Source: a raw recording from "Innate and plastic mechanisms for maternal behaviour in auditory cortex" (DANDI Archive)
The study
The authors image calcium in excitatory or inhibitory neurons of the auditory cortex of female mice while playing tones, recorded pup distress calls and calls morphed in tempo. They ask how much of the cortex's sensitivity to pup calls is innate and how experience with pups and oxytocin shape it.

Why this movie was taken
It is one of many recordings in a series following virgin females co-housed with a mother and litter, tested for retrieval every 12 hours and imaged at several stages. This female had just begun to retrieve pups. Calls with changed intervals between syllables were played; the session name includes 61f, listed as a prototypical call. Sound times are not stored. One grey panel shows in vivo two-photon imaging of a calcium indicator (not named) in excitatory neurons; a cell brightens as calcium rises with firing. The clip is 59.14 s, about 0.26 s per frame, from raw frames 735-968 of 2020. It is a 3-frame running mean (0.8 s), lightly smoothed, with fixed contrast, not corrected for motion or bleaching, so brief events are blurred and shifts may remain. Scale not recorded; orientation may be rotated or mirrored. The clip was not chosen for its content and may be uneventful.

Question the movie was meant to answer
Do excitatory neurons change in calcium while tempo-morphed pup calls are played, and if so which ones and when?

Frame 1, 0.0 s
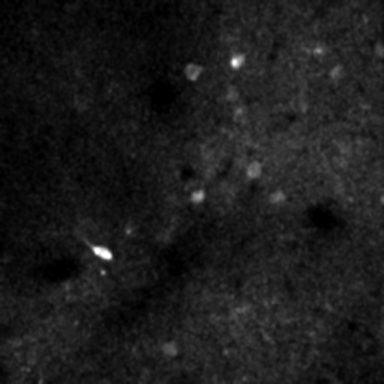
This is a patch of a living mouse's auditory cortex, where excitatory neurons carry a calcium indicator. When such a neuron fires, voltage-gated channels admit calcium, the indicator binds it and brightens, and pumps and buffers clear it over roughly a second, so each cell reports a slowed version of its spiking. Auditory cortical neurons usually respond sparsely, and the experiment probes which of them respond to pup calls with altered syllable intervals, in a virgin female who has just begun retrieving pups.

At this moment most of the labelled population appears quiet: about ten cell bodies stand out only modestly from the haze of neuropil, the mesh of dendrites and axons. One upper cell has a dimmer centre, as expected when the indicator stays out of the nucleus. Its neighbour is brighter, and a compact, spindle-shaped cell with a tapering process is far brighter still. A single frame cannot separate firing from high resting calcium or heavy indicator expression; the spindle cell's saturated signal could also mean an overfilled or unhealthy cell. The dark ovals and the oblique dark band are probably blood vessels or their shadows, which hold no indicator. Sound times are unknown, so none of this brightness can yet be tied to a call.

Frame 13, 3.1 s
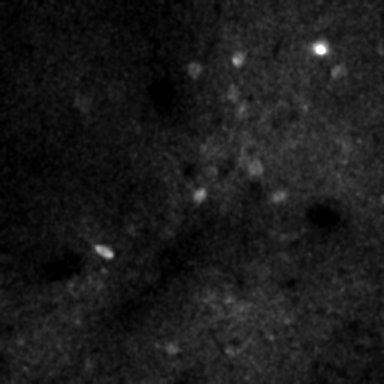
One excitatory neuron has begun to fire strongly while its neighbours stay near their earlier levels. It was a faint cell in the upper part of the patch until 2.0 s, stood out sharply by 2.6 s and is saturated at 3.1 s. A rise that steep probably reflects a burst of spikes opening calcium channels faster than pumps and buffers can clear the ion, though the running mean blurs its true onset. The dim cell just beside it does not follow, so this is not a field-wide brightening or a shift in focus, and it fits sparse cortical firing.

Meanwhile the spindle cell faded steadily over the first 1.5 s or so, then levelled off while still bright. This weakens my suggestion that it was simply overfilled or unhealthy: part of its initial signal was probably a calcium transient decaying over a high baseline, although slight tissue movement may have helped its process fade. Whether a call drove the new burst cannot be told without sound times.

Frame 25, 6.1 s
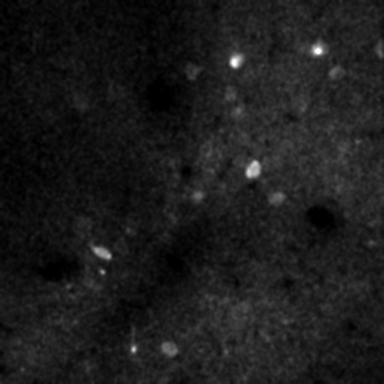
Activity has passed to other excitatory neurons one after another rather than spreading across the patch. A central neuron, faint until 3.6 s, fires strongly: its cytoplasm lights up as a ring around a dimmer nucleus at 4.1 s, and the soma nears saturation at 4.6 s while a dendrite shows beside it. The dendrite fades back into the neuropil by about 5.6 s, but the soma remains bright. Thin processes probably clear calcium faster because they have more membrane, and so more pumps, per volume.

An upper neuron follows, brightening between 5.1 and 5.6 s, while the first burster declines only slowly, suggesting continued spiking or slow clearance. Low in the patch, a bright spot with a thin process appears by 4.6 s and persists, possibly a neurite of an active cell lying out of plane. The tissue shifts slightly, so this spot and a modestly brighter cell beside it could partly reflect focus. The staggered onsets do not suggest one shared, synchronous response.

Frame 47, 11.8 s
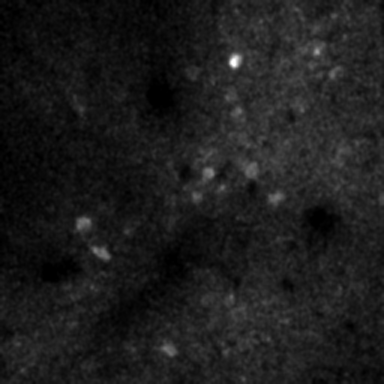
The excitatory neurons are following separate time courses: earlier bursters recover while others fire anew. The central neuron fades over about 4 s, its dimmer nucleus showing again, and the first burster sinks almost to its resting level by 11.8 s. Both take longer than the one-second clearance I first suggested, so spiking probably tapered off or the indicator releases calcium slowly.

The upper neuron dips just before 7 s, saturates again by 7.9 s and stays high until about 10.8 s, which suggests renewed, sustained firing. The low neuron flares between 6.1 and 6.7 s, falls halfway within about a second and is near rest by 10 s. That sharp rise and smooth decay make focus alone an unlikely cause, while the nearby neurite fades.

The cell beside the spindle neuron fires twice, peaking near 7.8 s and again at 11.0 s, and a small central neuron joins by 11.8 s. The spindle dims and recovers, peaking around the neighbour's second transient, from either activity or slight axial movement. Overlapping but unsynchronised transients could be ongoing activity or differently tuned call responses.

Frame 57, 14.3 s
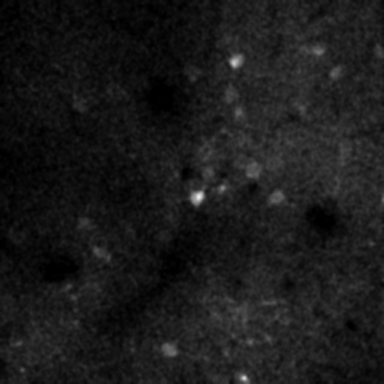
A new burst has begun in the central cluster, in the lowest of its neurons. Faint at 11.8 s, this cell rises through 12.3 s, shows a short process by 12.5 s and is near saturation by 13.1 s; it stays bright, with a modest decline by 14.3 s. A small bright spot next to it rises in step but fades sooner, as does the process. The spot may be a neurite of the same cell, which would again fit faster clearance in thin structures, or a separate neuron sharing its input.

The small central neuron that had just joined sinks back within about a second, so adjacent cells are not firing as a unit. The upper neuron declines gradually. The spindle and its neighbour fade together over 2 to 3 s from their peaks near 11 s, as expected when spiking has stopped and calcium is cleared; other cells and the vessel outlines hold steady, so a shared axial shift is less likely. At 14.3 s a compact spot at the lower edge starts to brighten, and fine processes appear nearby, from activity or focus. No call can yet be assigned.

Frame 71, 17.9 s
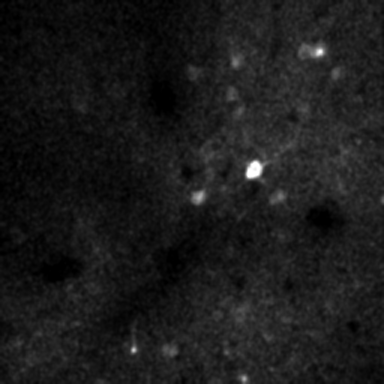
Two excitatory neurons fire strongly in turn, and both are probably repeat bursters. The upper cell with the dim neighbour, apparently the first burster, is rising by 15.6 s, saturates around 16.1 s and declines by 17.9 s. Its neighbour follows only weakly at the end, through modest firing or a small axial shift. A central neuron, probably the one that fired near 4 s, is faint at 16.6 s but by 17.4 s has a bright ring of cytoplasm around a dimmer nucleus and a visible dendrite. By 17.9 s the soma looks almost filled, from saturation or calcium reaching more of it.

A cell above the lowest central neuron rises and falls within about 2 s, while that lowest neuron and the upper neuron decline. The low spot with a thin process returns by 17.4 s, near the central burst; shared input, coincidence or focus could explain it. Repeated bursts could reflect call responses or spontaneous firing.

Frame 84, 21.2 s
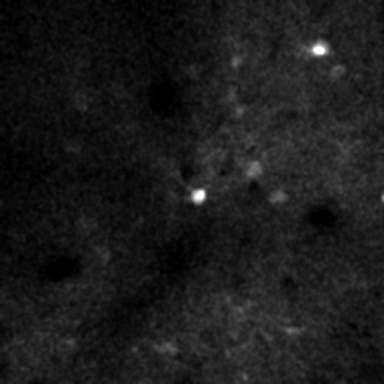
Two neurons that had fired before burst again as the central one recovers, so activity keeps returning to a small set of excitatory cells. The lowest central neuron, already modestly bright, saturates by 18.4 s, eases off through 20.7 s and brightens again at 21.2 s, probably as a further bout of spiking begins. The upper first burster sinks until about 18.9 s, then saturates by 20.2 s and holds, its third strong rise.

The central neuron loses its visible dendrite within half a second, but its soma takes about 3 s to fade, with the dimmer nucleus briefly visible again, which again fits faster clearance in thin processes. The first burster's neighbour peaks at 18.4 s while the burster dips, then fades as it rises; this suggests separate firing, although axial movement could contribute. Low in the patch, the spot with a process fades and a curved process shows only at 18.4–18.9 s, from activity or focus. Recurrence in a few cells could reflect repeated calls or intrinsically active neurons.

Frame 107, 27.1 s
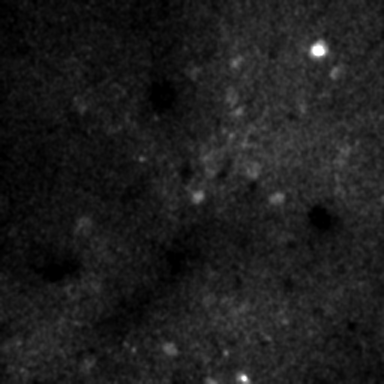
The two neurons bursting at 21.2 s part ways: the lowest central cell winds down while the upper first burster recovers only partly and then fires again. The lowest central neuron holds its renewed bout to about 22.3 s, then fades over about 4 s to a modest level as spiking probably tapers and calcium is cleared. The first burster declines until about 25.3 s, is climbing by 26.1 s and saturates by 26.6 s, its fourth strong rise, while its dim neighbour barely changes. That rise is therefore probably a fresh burst, not refocusing. A fine process beside it shows best at 23.3 s while the soma is falling, more likely a small axial shift than new firing.

The cell beside the spindle neuron, near the left-hand vessel, fires for a third time: it rises from 23.8 s, peaks at 24.6 s and sinks halfway within a second, a brief transient like its two earlier ones. The lower-edge spot lights up within the same half second as the first burster, near 26.1 to 26.6 s, although it first fired near 14 s without it; shared input or coincidence could explain this. The first burster's irregular intervals leave both calls and intrinsic activity possible.

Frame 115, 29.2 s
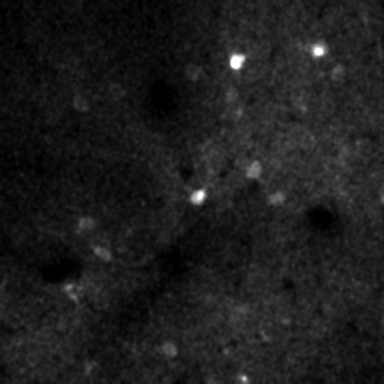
Two well-separated excitatory neurons switch on almost together, the closest match in onset so far. An upper neuron left of the first burster, probably the one that fired from about 5 s, is barely raised at 28.4 s but saturated by 28.9 s. The bright cell at the lower left of the central cluster, probably the repeatedly bursting lowest central neuron, climbs over the same half second. Shared input, perhaps a call, could recruit both, but the running mean hides exact timing and one coincidence proves little.

Before this, a central neuron brightens from 27.4 s, peaks around 27.9–28.2 s and is falling by 28.9 s, a weaker transient probably reflecting fewer spikes. The first burster stays saturated to 28.4 s, then begins to decline, and the lower-edge spot fades before flickering up again. From 28.4–28.7 s the spindle neuron, its neighbour and a process by the left-hand vessel also brighten weakly. Steady cells elsewhere and the vessel outlines do not change, so these are probably small transients that joined the same moment, though a local axial shift could contribute.

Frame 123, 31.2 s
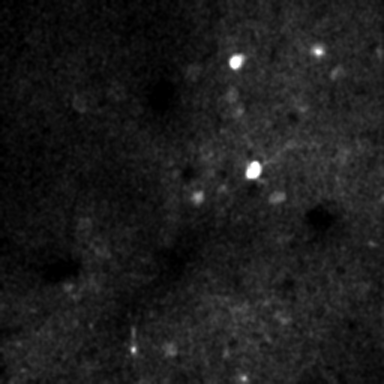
The central neuron fires again in two steps. It rises slightly by 30.0 s, when its dimmer nucleus shows, holds through 30.5 s and is saturated by 31.0 s, with a thin dendrite now visible. A few spikes probably preceded a stronger burst; the cell to its lower right barely changes, so refocusing is unlikely to be the cause.

The low spot with a thin process, faint at 30.0 s, lights up in the same half second. If these are the same structures as before, they have now paired near 4, 17 and 31 s, making coincidence less likely and shared input more so; the spot stayed quiet during the central neuron's weaker transient near 28 s. The roughly 13 s spacing could reflect a repeating sound, but three events without sound times cannot show it.

The upper neuron stays saturated while its partner at 28.9 s, the lowest central neuron, fades within about 2 s, so their shared onset did not bring equally sustained activity. The spindle neuron, its neighbour and the process by the left-hand vessel dim together after peaking near 29.3 s, as expected when brief transients are cleared.

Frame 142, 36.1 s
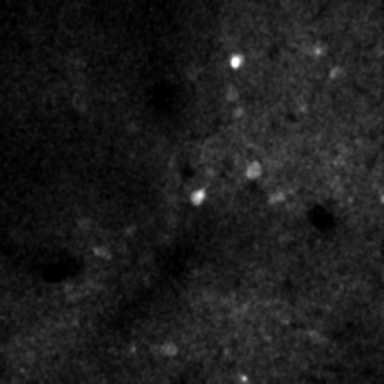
The central neuron's burst ends quickly, and activity passes to the lowest central neuron. The central cell's dendrite is lost by 32.0 s and its soma falls most of the way by 32.8 s, reaching a low near 34.8 s. It then brightens slightly at 35.3–35.8 s, probably from a few further spikes. The low spot and its process fade over about the same time, so the pair now match in decline as well as onset, which modestly strengthens shared input or a common cell.

The lowest central neuron brightens steeply between 32.8 and 33.5 s, eases slightly and rises again to 35.8 s, suggesting further spikes. The lower-edge spot rises in the same step but fades by 35.3 s; it accompanied a different cell at 27 s, so any link is loose. The upper neuron does not simply stay saturated: it eases until 33.3 s, then climbs back to full brightness by 34.0 s before declining again. A second bout of firing therefore renewed its calcium, within half a second of the lowest central neuron's rise. The first burster declines, with only a slight hump near 34 s. A faint cell just below the upper dark oval flashes at 32–32.5 s, and the spindle neuron brightens weakly near 35.5 s.

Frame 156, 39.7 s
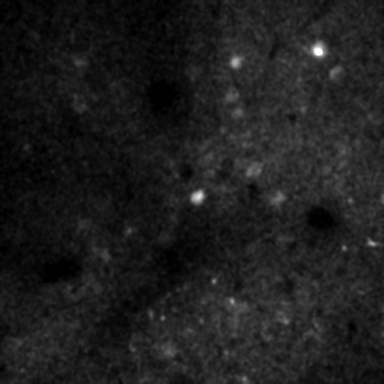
The first burster fires strongly again, its fifth steep rise: still weak at 36.6 s, it is saturated by 37.4 s and stays so through about 39.2 s, before easing slightly. Its dim neighbour barely changes, so refocusing is unlikely. The lowest central neuron dips at 36.4–36.6 s and then brightens over the same interval, peaking around 37.4 s and falling more quickly. At 28.9 s this cell rose with the upper neuron instead. Its changing partners suggest passing shared input or chance overlap rather than a fixed ensemble, and still do not identify a call.

The upper neuron finally winds down, declining gradually over about 3 s as sustained firing probably stops and calcium is cleared. The central neuron brightens slightly once more by 37.1 s and then sinks towards rest, so its lingering glow came partly from small further bouts rather than only from leftover calcium.

From 38.4 s, bright points appear low in the patch, first two and then many more, joined by a short process near the right-hand vessel by 39.2–39.7 s. The surrounding neuropil there also brightens, while vessel outlines and steady cells hold. These are probably neurites active within the same second or two, though a small axial shift in that corner cannot be excluded.

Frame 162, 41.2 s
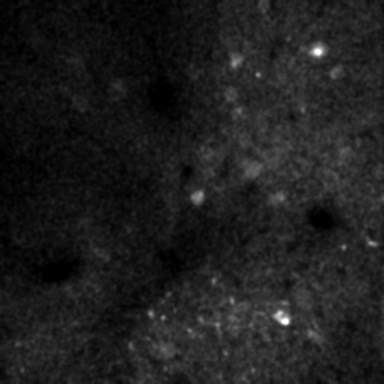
A neuron low in the patch, left of and below the right-hand vessel, now starts firing as the lowest central cell winds down. Its faint ring glows modestly to about 40.2 s and dips at 40.5 s, then brightens through 40.7 and 41.0 s to near saturation on one side by 41.2 s, while its presumed nucleus stays dimmer. That pattern fits calcium entering during a burst and binding indicator in the cytoplasm. Fine processes also emerge beside it by 41.0 s; they could be its own active dendrites or other neurites. It is not the low neuron that flared near 7 s, which lies further left, near the spot with a process, and stays quiet now.

The lowest central neuron fades steadily over the same interval, and the first burster declines only slightly, so the new rise is not field-wide. The scattered points low in the patch dim near 40.5 s and return as this neuron fires, which suggests neurites sharing its drive rather than a lasting change of focus. A faint cell near the upper dark oval flashes at 40.0–40.4 s and is fading by 41 s, like a brief transient. A small axial shift may still contribute to the faintest structures. No call can be assigned.

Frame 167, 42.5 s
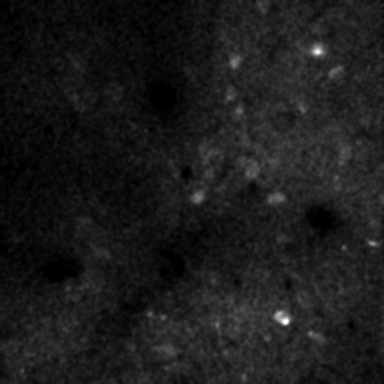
The low neuron has reached the top of its transient and is only beginning to recover. Its soma peaks near 41.7 s, stays near saturation on one side through about 42.0 s, with the presumed nucleus still dimmer, and eases by 42.5 s. Spiking has probably slowed or stopped, while calcium clearance and indicator unbinding lag behind.

The fine processes beside it and most of the scattered neurite points fade together after 41.5 s, sooner than the soma. Thin processes may again be clearing calcium faster, but the points lie well beyond this cell, so if they are active neurites they probably belong to other neurons that share its input. Steady cells and vessel outlines elsewhere do not change with them, so axial movement is not needed to explain the loss, though a small local shift could add to it. An oblique structure to this neuron's lower right, faint before the burst, stays visible and may be another cell or dendrite with raised calcium.

The lowest central neuron and the first burster keep declining. No new strong burst starts, so the population is quieting.

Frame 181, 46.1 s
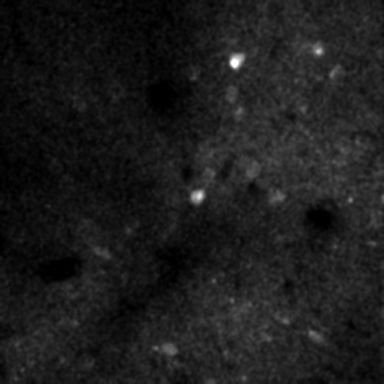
Activity returns as the lowest central neuron and then the upper neuron begin fresh bursts. The central cell stays modest through 44.8 s, is bright by 45.6 s and eases slightly by 46.1 s. The upper neuron is still weak at 45.6 s but saturated half a second later. They also switched on close together near 29 s, so this second pairing makes shared input somewhat more plausible, although the stagger now suggests they are not triggered in lockstep, and chance remains possible.

Before this, the low neuron drops most of the way between 43.0 and 43.8 s, then fades slowly, consistent with clearance after spiking stopped. Just left of it, a cell emerges as a thin cytoplasmic ring around a dark nucleus, peaking near 45 s and nearly gone by 46.1 s. Further left, the neuron that flared near 7 s rises from 44.3 s, peaks at 44.8 s and fades more slowly. Their quick rises and slower decays, with steady cells and vessel outlines unchanged, make weaker calcium transients more likely than an axial shift. The first burster also humps slightly at 44.8 s, within the same half second, before its decline resumes.

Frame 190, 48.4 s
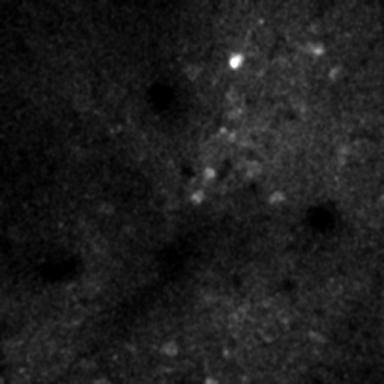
The upper neuron and the lowest central neuron, which switched on within about half a second of each other, separate again. The upper cell stays bright, easing until 48.1 s and then climbing again at 48.4 s, probably as a further bout of firing begins. The central cell falls over about 1.5 s to a modest level, as calcium is cleared after a shorter bout. The same divergence followed their pairing near 29 s, so any shared input seems to start the two cells without setting how long each fires.

The cell just above the lowest central neuron brightens by 46.6 s, sinks by 47.6 s and rises again by 48.1–48.4 s while its neighbour does not. These look like two weak transients, perhaps a few spikes each. The first burster, which had been fading, also turns upward at 48.4 s. Small points, probably neurites, emerge higher up at 48.1 s, as nearby faint cells change outline and the process by the left-hand vessel disappears. Near-simultaneous weak activity could do this, though a small axial shift may contribute. At the lower edge a different structure from the earlier spot, just beside it, brightens to a peak near 47.6 s, from activity or focus.

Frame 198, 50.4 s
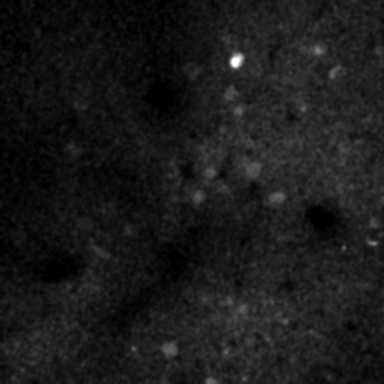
The upper neuron renews its calcium while most of the patch quiets. Its soma had eased by 48.1 s, refills to full brightness by 48.9 s and then declines slowly, so a second bout of spiking on top of the first probably keeps it bright for more than 4 s. The cell just above the lowest central neuron peaks around 48.6 s and then fades over almost 2 s. The small neurite-like points higher up are mostly gone by 49.2 s, so that cell's second rise probably was a weak calcium transient rather than only an axial shift. The first burster makes a small, brief rise as well, peaking at 48.9 s and gone by about 50.4 s, so three upper and central cells were active within the same half second. The lowest central neuron just dims as its calcium is cleared.

Several other cells gain outline without a steep rise: two below the upper neuron, and a central cell, probably the one that burst near 31 s. A process by the left-hand vessel also reappears. Their slight, gradual emergence favours axial movement over shared firing. Bright short fragments below the right-hand vessel show only at 50.4 s, too late to judge as neurite activity or focus.

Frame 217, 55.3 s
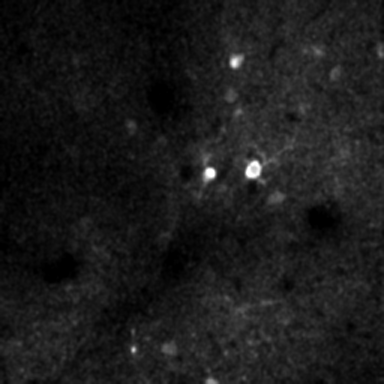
Two central excitatory neurons burst in succession, ending the quiet spell. The left one, probably the cell just above the lowest central neuron, is faint at 53.8 s and saturated by 54.5 s. A small spot above it rises too but fades sooner. This spot lies on the other side of the cluster from the one that lit up near 13 s beside the lowest central neuron, which now stays dim.

The central neuron follows, weak at 54.5 s but by 55.3 s with a saturated cytoplasmic ring, a dimmer nucleus and several dendrites, as calcium also rises in its processes. The cell to its lower right barely changes, so refocusing is unlikely. The low spot and its process light up in the same step, their fourth pairing, which strengthens shared input or a common cell. The gap of about 24 s since the last pairing is nearly twice the earlier 13 s spacing, so a repeat with one miss remains possible but unproven.

The upper neuron fades until about 52.5 s, then fires again, peaking near 54.0 s before easing. The second lower-edge structure also flares near 53.3 s. A faint cell by the upper dark oval flashes at 54.3–54.8 s as the left central cell fires, a brief transient like its one near 32 s.

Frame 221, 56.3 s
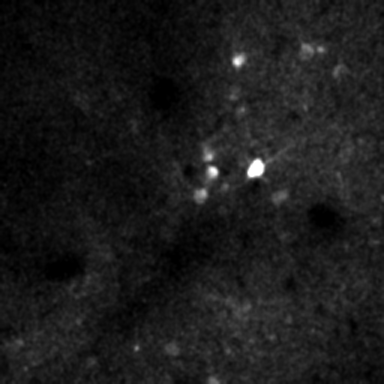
The central neuron's burst reaches its height while the cell to its left already recovers. The central soma's dimmer nucleus is lost by 55.6 s, as calcium climbs further and saturation hides the ring, and the soma stays filled through 56.3 s. Its short dendrites fade after 55.6 s and the long one thins, which again fits faster clearance in thin processes. The left cell dims gradually, as its spiking probably tapers.

The low spot loses its process by 55.8 s and has lost about half its added signal by 56.1 s, while the central soma remains saturated. The pair therefore matched in onset but not in decline this time, although the tissue moves sideways at 55.8 s, and an axial component could dim the spot.

The lowest central neuron emerges from 55.8 s, and the spot above the left cell from 56.1 s; both keep brightening to 56.3 s, suggesting modest firing. The upper neuron turns upward at 56.3 s, so it and the lowest central neuron again rise within half a second, as near 29 and 46 s. The left cell of the upper pair also brightens, roughly as the tissue moves, while steady cells change little; a weak transient is likely there, but refocusing may contribute.

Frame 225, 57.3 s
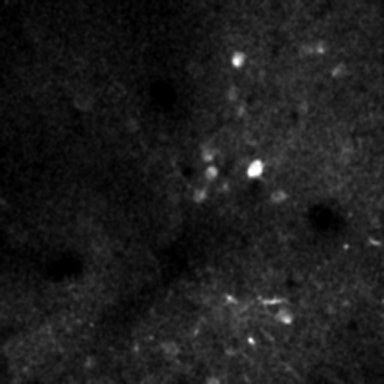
The central neuron's burst outlasts those of its neighbours, while a group of structures low in the patch brightens. Its soma is still saturated at its core at 57.3 s, but the filled area has shrunk, so spiking is probably tapering while calcium remains high. Its long dendrite is lost after 56.8 s. The left cell continues to recover. The lowest central neuron and the spot above the left cell peak near 56.3–56.6 s and then fade, so their firing was brief and modest. The upper neuron peaks at 56.8 s after another short bout.

Below the right-hand vessel, a short process and the soma that fired near 41 s brighten together from 56.6–56.8 s through 57.3 s, as do several scattered points, probably neurites. The tissue had already moved sideways almost a second earlier, and steady cells hold, so a renewed burst in this neuron with activity in nearby dendrites is more likely than refocusing alone. The spread of the points beyond the cell suggests that other neurons share its drive. A small axial shift cannot be excluded, and it could also hide the central dendrite, so that loss is weak evidence for faster clearance here.

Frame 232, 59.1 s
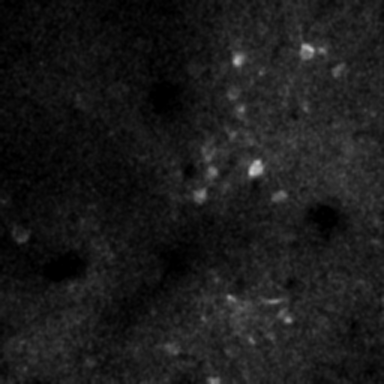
The central neuron recovers, the upper neuron winds down, and one of the upper pair begins to fire. The central soma dims steadily and is no longer saturated by 58.4 s, then dims unevenly by 59.1 s, as spiking probably stops and calcium is cleared. The upper neuron also fades, about 13 s after its onset near 46 s, a span filled by several renewed bouts rather than one unbroken response.

The new burst is in the left cell of the upper pair, the neighbour of the first burster: weak at 58.6 s, it shows a bright cytoplasmic ring around a dimmer nucleus by 58.9 s and brightens further. It rose before near 18.4 s and, weakly, near 56.3 s. The first burster itself stays dim, so refocusing may restore some outline but is unlikely to explain the rise, and the two adjacent cells again fire separately.

An isolated cell beyond the left-hand vessel emerges, peaks near 58.4 s and fades, from a weak transient or focus. The low soma, process and points dim together over about a second, as calcium would clear after a shared bout, though a shift is not excluded. Throughout the clip, a few excitatory neurons fire repeatedly on largely separate schedules; without sound times, call responses cannot be distinguished from spontaneous activity.

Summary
Excitatory auditory cortical neurons carry a calcium indicator. Firing opens voltage-gated channels, calcium enters and the cell brightens, then clearance and indicator unbinding dim it over seconds. Activity here was sparse, repeated and mostly staggered; onsets across 22 cells and neurites coincided no more often than chance. The first burster, the right cell of the upper pair, saturated by about 3 s and fired strongly again near 16, 20, 27 and 37 s, with weak rises later. Its left neighbour fired at other times, near 18, weakly at 56, and at 59 s. A central neuron burst near 4, 17, 31 and 55 s, sometimes showing dendrites, with weaker rises near 28 and 36 s. The lowest central neuron made many shorter rises. The upper neuron was bright from about 29 to 37 s and from 46 to 58 s, kept up by renewed bouts near 34, 48.5, 54 and 56.5 s. The spindle cell's initial brightness decayed by about 17 s with two smaller bouts on the way, so a lasting high baseline is unlikely.

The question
The movie answers this partly. Excitatory neurons clearly change in calcium, several-fold in the central, upper, first-burster and lowest central cells, while other cells in the same plane and the vessel outlines stay steady. Focus alone cannot do this, and most brief, weak flashes also rise fast and decay like transients; the faintest structures remain ambiguous.

The movie does not show that calls caused any of this. Sound times are missing, and onsets show only a weak tendency to repeat every 13 s or so. In another clip of the same field, taken during frequency sweeps, the central, first-burster and lowest central neurons also burst repeatedly, so their firing is not specific to pup calls. The upper neuron was nearly quiet during that sweep clip but strongly active in this and a second tempo-call clip. That is a lead, not evidence of tuning, because single minutes are being compared. Sparse activity is usual: in awake rats, a sound typically drives strong firing in under 5% of auditory cortical neurons at any instant (PMC2214813).

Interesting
1. The central neuron and the distant low spot with a process brightened together near 4, 17, 31 and 55 s, a match that no time shift of the two traces reproduced. In the sweep clip the link was loose: the spot fired once without the neuron, and the neuron burst twice without it. Shared input is therefore more likely than one common cell. Confidence is moderate, because events are few and focus affects the spot. Motion-corrected correlations over the full recordings and volume imaging would test it.

2. The upper and lowest central neurons rose within about half a second of each other near 29, 33, 46 and 56 s, yet the upper stayed high for longer. Shared input might start firing while cell properties or further input set its duration. Confidence is low for shared input, since the lowest central cell fires so often that chance could nearly explain the overlap, and moderate for different durations. Longer recordings and targeted spike recording would help.

3. Adjacent cells in the upper pair were bright at different times, the left one rising near 18 and 59 s while the right one was low. This suggests separate inputs or tuning. Confidence is moderate to high for separate firing and low for tuning. Sound-aligned trials would show whether each prefers different calls.

4. Low in the patch, scattered neurites brightened with a soma near 40–42 s and again near 57 s. They may be dendrites and axons driven together. Confidence is moderate, because a small local axial shift could add to it; stacks with axial tracking would decide.

